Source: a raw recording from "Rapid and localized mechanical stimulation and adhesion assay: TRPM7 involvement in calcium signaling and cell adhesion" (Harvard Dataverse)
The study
The authors vibrate the soft gel beside human umbilical vein endothelial cells (HUVECs) with a glass probe and follow intracellular calcium. One series varies gel coating; the other compares siRNA against the ion channel TRPM7 with non-targeting siRNA.

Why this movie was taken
It is one of many recordings made to compare responses between conditions, not chosen for what it shows. This field had TRPM7 siRNA two days earlier (from the file name), on fibronectin-coated 20 kPa polyacrylamide at 37 C. Left: DIC. Right: same field, YPet/ECFP ratio of the Cameleon calcium sensor (higher = more calcium), log colour scale: blue 1.5 or less, cyan 2.0, green 2.7, yellow 3.7, red 5 or more. Brightness follows sensor fluorescence; colour in dim areas is unreliable. 40x widefield, about 0.4 µm per pixel (inferred). 19 unevenly spaced frames: 0, 30, 60, 90, 120, 201, 206, 211, 216, 221, 228, 234, 243, 273, 303, 333, 363, 393, 423 s. The stimulus falls between frames 5 and 6 (120-201 s), during an imaging pause: per the paper, the probe was set 6 µm from the cell edge, vibrated briefly (about 207 Hz) and lifted. Vibration is not filmed; probe position is not logged. Fluorescence was smoothed and background-subtracted; no bleach or drift correction.

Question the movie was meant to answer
Does the calcium ratio in a TRPM7 siRNA-treated cell differ before and after the vibration, and if so when and where?

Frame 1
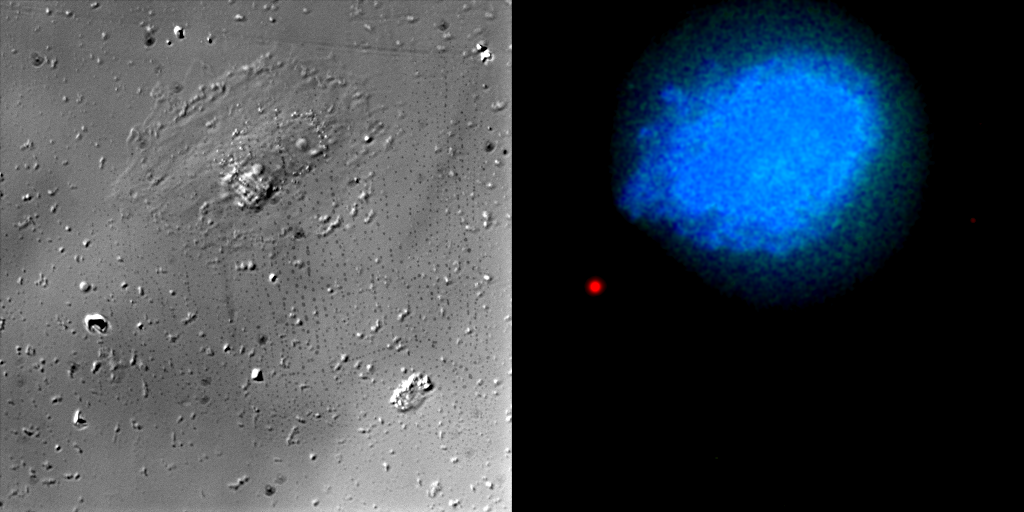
The system is a single human endothelial cell, spread thin on a soft fibronectin-coated gel that it would normally grip through integrin adhesions coupled to its actin cytoskeleton. At rest, pumps such as PMCA and SERCA keep cytosolic calcium low by pushing it out of the cell or into the ER. When the gel is shaken, force should pass through the adhesions to the membrane and could open mechanosensitive channels, with ER release able to amplify the entry. TRPM7, a calcium- and magnesium-permeable channel fused to a kinase, is one candidate entry route. The siRNA should have lowered its level, though this movie cannot show how much remains in this cell.

The cell is now at rest. Its Cameleon ratio is low, near 1.7 to 1.8, and fairly even across the body, with no local hot spot or wave, so residual TRPM7 and the other leaks are balanced by the pumps. The dim halo around the cell is probably illuminated background rather than cell margin, since it forms a circle extending past the outline seen in DIC. In DIC the cell has a broad, flat lamella and organelles crowded around the centre, and it does not look rounded or blebbing. It touches no visible neighbour, so any later rise would probably arise in this cell rather than arrive through junctions.

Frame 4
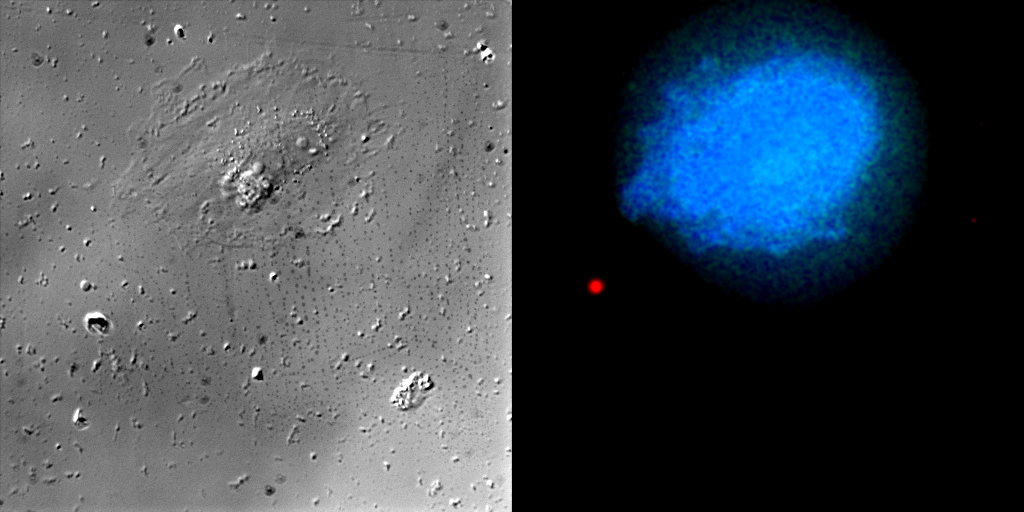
The cell is still holding its resting calcium balance, now at 90 s by the recording schedule and before any vibration. Pump extrusion still matches leak through residual TRPM7 and other channels: the Cameleon ratio stays near 1.7 to 1.8 across the body, with no spike, wave or oscillation in the sampled frames. The region around the organelle cluster reads very slightly higher in the last two samples. That drift, about 0.02, is too small to call a calcium signal, and uneven bleaching of the two fluorophores could explain it. A brief transient between the 30 s samples could also have been missed.

The cell remains active mechanically. At one end of its lower margin a sensor-filled lobe has pushed out by about 4 µm since the start, and DIC shows a more distinct edge there. This is probably a small actin-driven protrusion, since focus alone would not carry sensor-filled cytoplasm outward. It proceeds without a detectable calcium rise, showing that this cell remodels its margin on its own before the stimulus.

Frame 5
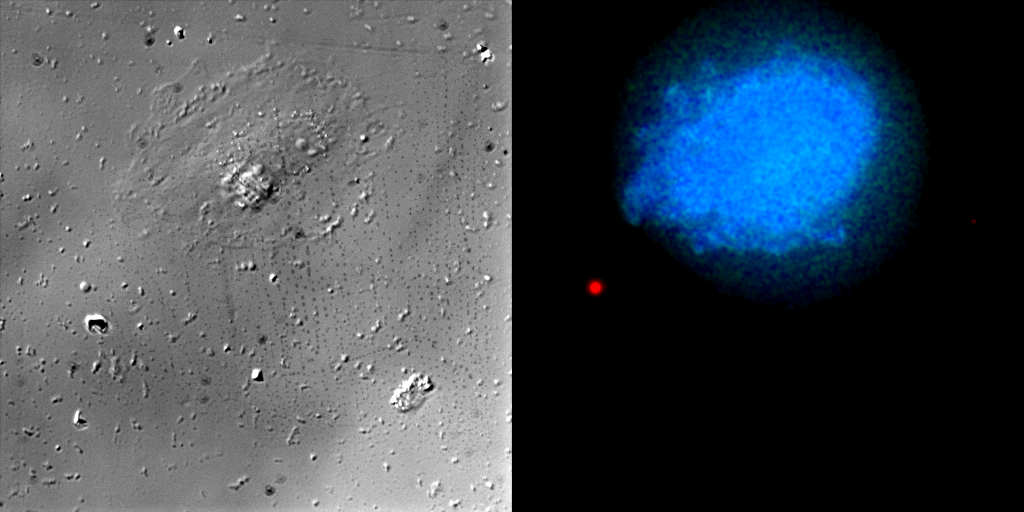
The cell reaches the last sample before vibration (120 s by the recording schedule) with its calcium balance unchanged. The Cameleon ratio still sits near 1.7 to 1.8 across the body, and the slightly higher reading over the organelle cluster has not grown into a local rise or wave. Extrusion by the pumps therefore still matches leak. Five quiet samples over two minutes make slow spontaneous oscillation unlikely, although spikes shorter than 30 s could be missed.

The lobe at the end of the lower margin has extended by roughly another micrometre, while the rest of that margin keeps its bowed, uneven outline. This is probably continued local actin assembly in an adherent lamella. The newly extended lobe shows no clear excess in the ratio, though it is too dim to exclude a small calcium entry.

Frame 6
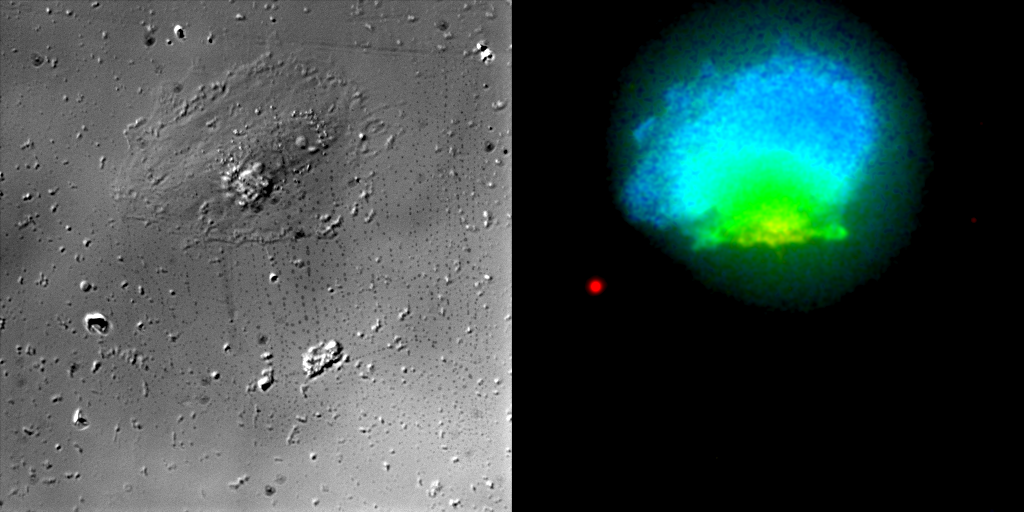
The cell has now responded with a steep local rise in cytosolic calcium, seen in the first sample after vibration (201 s by the recording schedule). The Cameleon ratio reaches about 3 to 3.3 in a band along the lower margin, falls to about 2.2 near mid-cell and is only about 0.1 above rest at the opposite edge. This gradient suggests that calcium entered at the lower margin, probably the side nearest the probe, and spread inward against buffers and pumps. The far third rose by less than a fifth as much as the near third, so this is a local response by the criterion used in similar HUVEC work, where 80% of untreated cells responded globally and blocking stretch-activated channels, PLC or ER refilling made most responses local (PMC3203865). Entry with little ER amplification is therefore likely. Onset and peak fell within the pause, so the rise may already be fading.

The entry route is unresolved: residual TRPM7, other mechanosensitive channels such as Piezo1 or TRPV4, or a small membrane tear. Loose material beside this edge was swept away, so fluid shear may have contributed. Knockdown here is unmeasured.

The cell stays spread, but its lower margin has pulled in by 2 to 3 µm and straightened, leaving a thin strand, probably a retraction fibre, tied to the gel. Marks on the gel beside it have not moved, so the edge itself retracted. On the left, a ruffle has pushed out by roughly 3 µm.

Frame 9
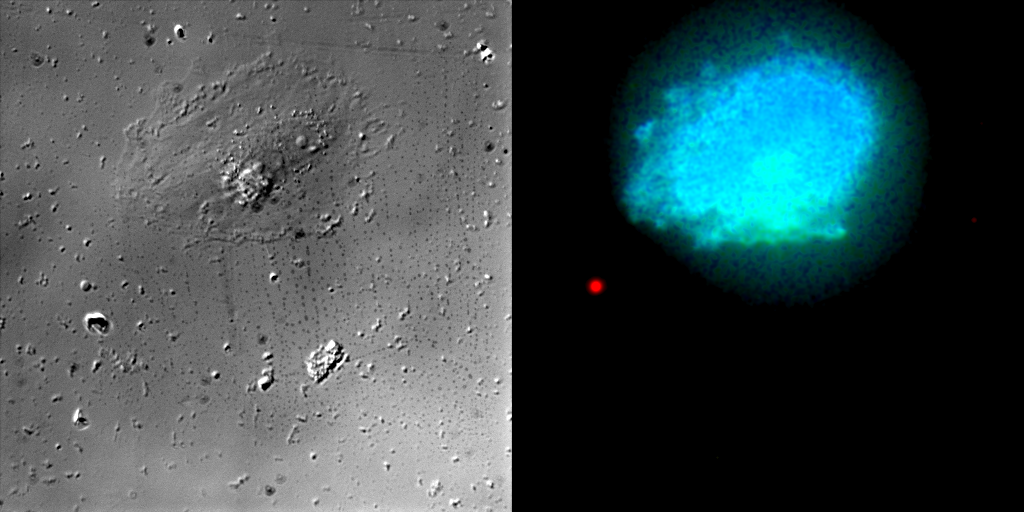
The cell is now clearing and redistributing the calcium. Over about 15 s (201 to 216 s by the recording schedule), the Cameleon ratio along the lower margin falls from roughly 3 to a little above 2, in successive steps. The left lobe edges up from about 1.9 to nearly 2.0 at 211 s and then turns down, as expected if some calcium diffuses there from the entry side. The far side barely changes, at 1.84 to 1.88, so little of the signal reaches it. The average excess over the whole cell roughly halves in the same 15 s, so net removal by PMCA, SERCA and probably mitochondria already dominates over simple spreading. No sharp front crosses the cell, so a regenerative ER wave is unlikely in this interval, though local ER release earlier remains possible.

The fast decline supports a brief influx that has largely ended: channels closing, or a small tear resealing. A large open wound would be expected to keep the margin high. The region over the organelle cluster falls along with its surroundings, to about 2.0, staying only marginally higher than them.

The cell stays spread in DIC, with its lower margin still in the drawn-in position and no blebbing.

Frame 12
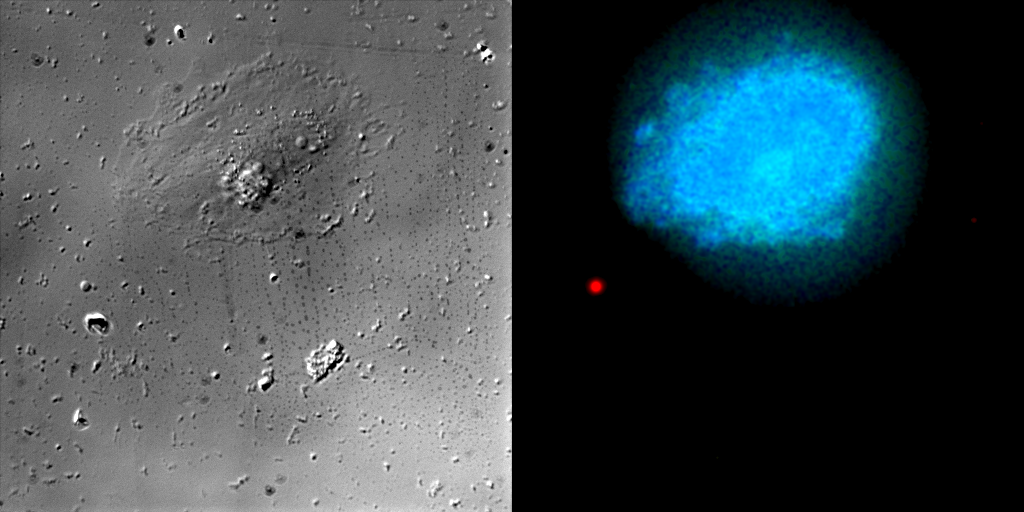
The cell is now lowering calcium across the regions that had risen, from about 216 to 234 s by the recording schedule, and is approaching its resting balance. The lower margin falls from about 2.1 to 1.9 and the left lobe from 1.94 to 1.83, while the far side stays almost level near 1.85. Because the former source and the lobe that filled later decline together without an equal gain elsewhere, diffusion alone cannot explain this: calcium is leaving the cytosol, probably through PMCA, SERCA and mitochondrial uptake. The fall is steepest first and then slows, as expected when extrusion weakens near rest, and it leaves the cell nearly even at about 0.1 above its earlier level. No second rise appears, which argues against sustained entry or oscillation so far.

A rounded patch overlapping the organelle cluster stands out as its surroundings drop, near 1.93 against 1.87. Nearly all of that excess was already present before vibration, so it is mostly a sensor or thickness offset. The small remainder could reflect slightly slower clearance in or around the nucleus.

The cell remains spread, with no further contraction in DIC.

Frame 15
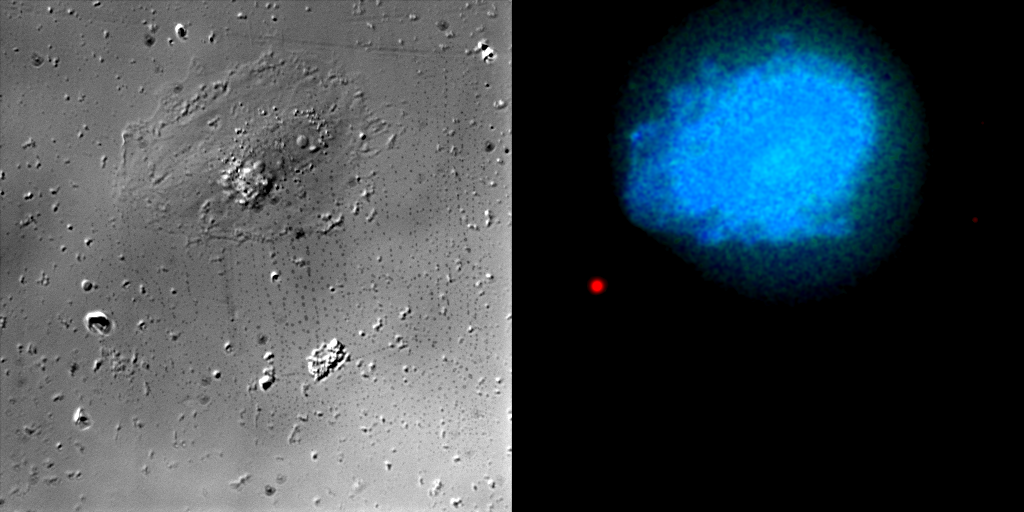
The cell has nearly completed its recovery by about 303 s on the recording schedule, roughly 100 s after the first post-vibration sample. The Cameleon ratio drifts from about 1.85 to 1.80 over this 69 s, far more slowly than the initial fall, as expected when PMCA and SERCA pump a nearly cleared cytosol back to balance with leak. It remains about 0.05 above the level before vibration everywhere in the cell, which could be a little uncleared calcium or slow drift of the sensor. The lower margin, where calcium probably entered, no longer stands out, so no persistent local entry is detectable there.

The patch over the organelle cluster falls in parallel, from about 1.93 to 1.87, keeping nearly the small excess it had at rest. That supports real clearance there on top of a regional offset.

The left lamella is remodelling: its edge becomes a distinct ridge in DIC, and a small sensor-rich spot shifts outward by a few micrometres. This is probably ruffling or modest protrusion, and it occurs without a resolvable local calcium rise, though this thin region is dim.

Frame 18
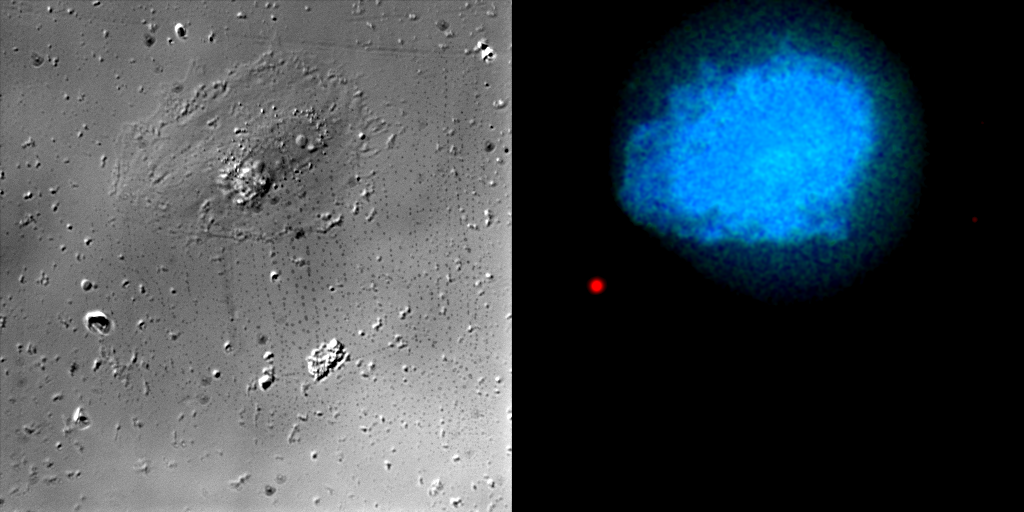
The cell is holding its recovered balance, with pump extrusion matching leak from about 303 to 393 s by the recording schedule. The Cameleon ratio stays near 1.8 in all four samples, a steady 0.05 or so above the level before vibration, and the lower margin shows no renewed rise. That argues against a persistent tear, sustained channel opening or slow oscillation after the vibration, though spikes shorter than 30 s could be missed; the small even offset may be sensor drift. The patch over the organelle cluster has stopped falling and remains near 1.86, with the same excess over its surroundings as at rest, so this is more likely a regional sensor offset than calcium still trapped in the nucleus.

The left lamella keeps remodelling: its ridge flattens, the sensor-rich spot fades, and the lower part of that edge moves outward by roughly 2 to 3 µm. A ruffle has probably settled into a thin, actin-driven protrusion. No calcium rise accompanies it, and with similar small edge movements before vibration, a link to the stimulus cannot be established. The lower margin does not re-extend and creeps in by about another micrometre.

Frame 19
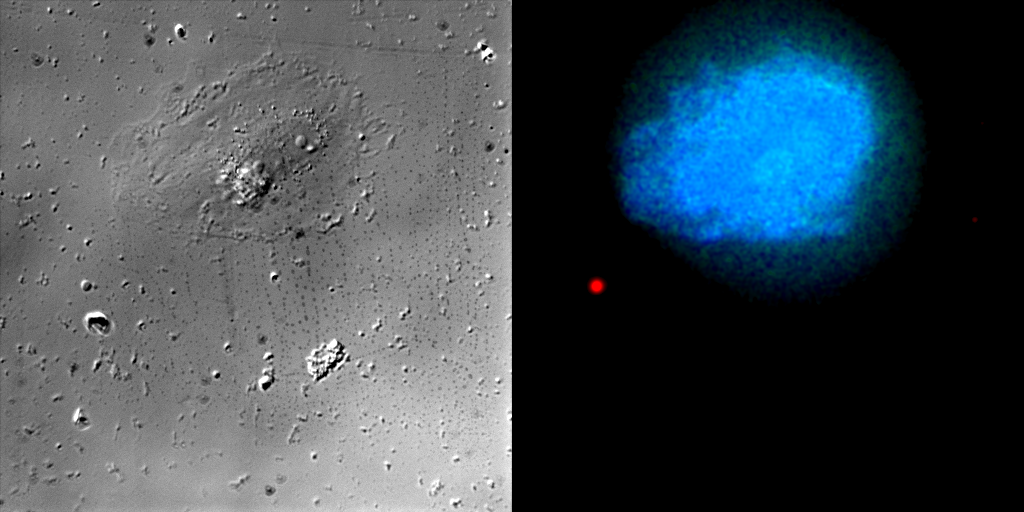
The cell ends the recording in the same steady calcium balance, with pump extrusion still matching leak at 423 s. The Cameleon ratio stays near 1.8 across the body, within about 0.05 of its starting level. The lower margin shows no second rise, and the patch over the organelle cluster keeps its slight, stable excess, which again favours a sensor offset there. The left lamella's edge becomes fainter in DIC, with only marginal shifts in outline, so the thin protrusion has probably flattened further, or focus has drifted slightly.

Over the whole recording, this siRNA-treated cell went from quiet to a strong but local rise at its lower margin, seen at 201 s, and largely cleared it by about 234 s. It therefore kept both a working calcium entry or release route and effective clearance, but the signal did not become a large cell-wide rise in any sampled frame. It stayed spread, apart from a lasting retraction of a few micrometres along the margin that responded. Without measured knockdown, or samples during the pause, TRPM7's share and the true peak remain unknown.

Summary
This endothelial cell keeps cytosolic calcium low because pumps such as PMCA and SERCA balance leak through channels. Force on its adhesions or membrane could upset that balance by opening mechanosensitive channels or releasing ER calcium. From 0 to 120 s it was quiet, with a Cameleon ratio near 1.7 to 1.8 and no spikes in five samples, while one small lobe of its lower margin protruded by about 5 to 6 µm. After vibration in the unfilmed pause, the 201 s sample showed a steep gradient: about 3 to 3.3 along the lower margin, about 2.2 mid-cell, and only about 0.1 above rest at the far side. By 216 s the margin had fallen to a little above 2. The left lobe peaked just below 2.0 at 211 s, as expected if some calcium spread there, while the far side barely changed and the average excess halved, showing net removal. By 234 s the cell was nearly even at about 0.1 above rest. It settled near 1.8 by about 303 s, some 0.05 above its starting level (possibly sensor drift), and held there to 423 s, remaining spread.

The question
Yes, within this cell. The ratio was low and even before vibration (0 to 120 s), highest along the lower margin in the first sample after it (201 s), and mostly recovered by 234 s. The displayed 120, 216 and 303 s frames show baseline, fading rise and near recovery. At 201 s the far third rose less than a fifth as much as the near third, a local response by the criterion of earlier HUVEC work, in which most untreated cells responded globally and blocking stretch-activated channels, PLC or ER refilling favoured local responses (PMC3203865). Two non-targeting control cells from the same dataset rose cell-wide to near the top of the scale. Three other TRPM7 siRNA cells varied: one rose cell-wide, one had a weak local rise, and one had a rise that spread from one end. A weaker, local response is thus compatible with reduced TRPM7 but not diagnostic of it. Timing and place are only partly answered: onset and true peak fell within the pause, and the probe position is not logged. Probe placement or fluid shear cannot be excluded, and knockdown in this cell is unmeasured.

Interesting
First, the lower margin, where calcium rose most, retracted by 2 to 3 µm between 120 and 201 s, straightened, left a thin strand on the gel, and crept in a little further by 423 s. Nearby gel marks stayed put and the sensor edge moved too, so confidence in the retraction is high; its cause is uncertain. It could be local calcium- or Rho-driven contraction, or adhesions torn by the vibration. Imaging F-actin and paxillin, with and without BAPTA or ROCK inhibition, would test it.

Second, the rise stayed local. Entry may have been too small to trigger ER release, perhaps because TRPM7 was depleted: in human mesenchymal stem cells, force-induced ER release depends on TRPM7 (PMC4337650). Confidence is low from one cell. Comparing knockdown level with the far-to-near ratio, with thapsigargin in control cells, would test this.

Third, the left lamella pushed out a ruffle of about 3 µm by 201 s, then formed a ridge, flattened and protruded by another 2 to 3 µm after calcium had largely recovered. It may be ordinary ruffling or a polarity response. The movement is fairly certain, the link to vibration weak, since a lobe also protruded before it. Tracking edges in sham-stimulated cells, with Rac inhibition, would help.

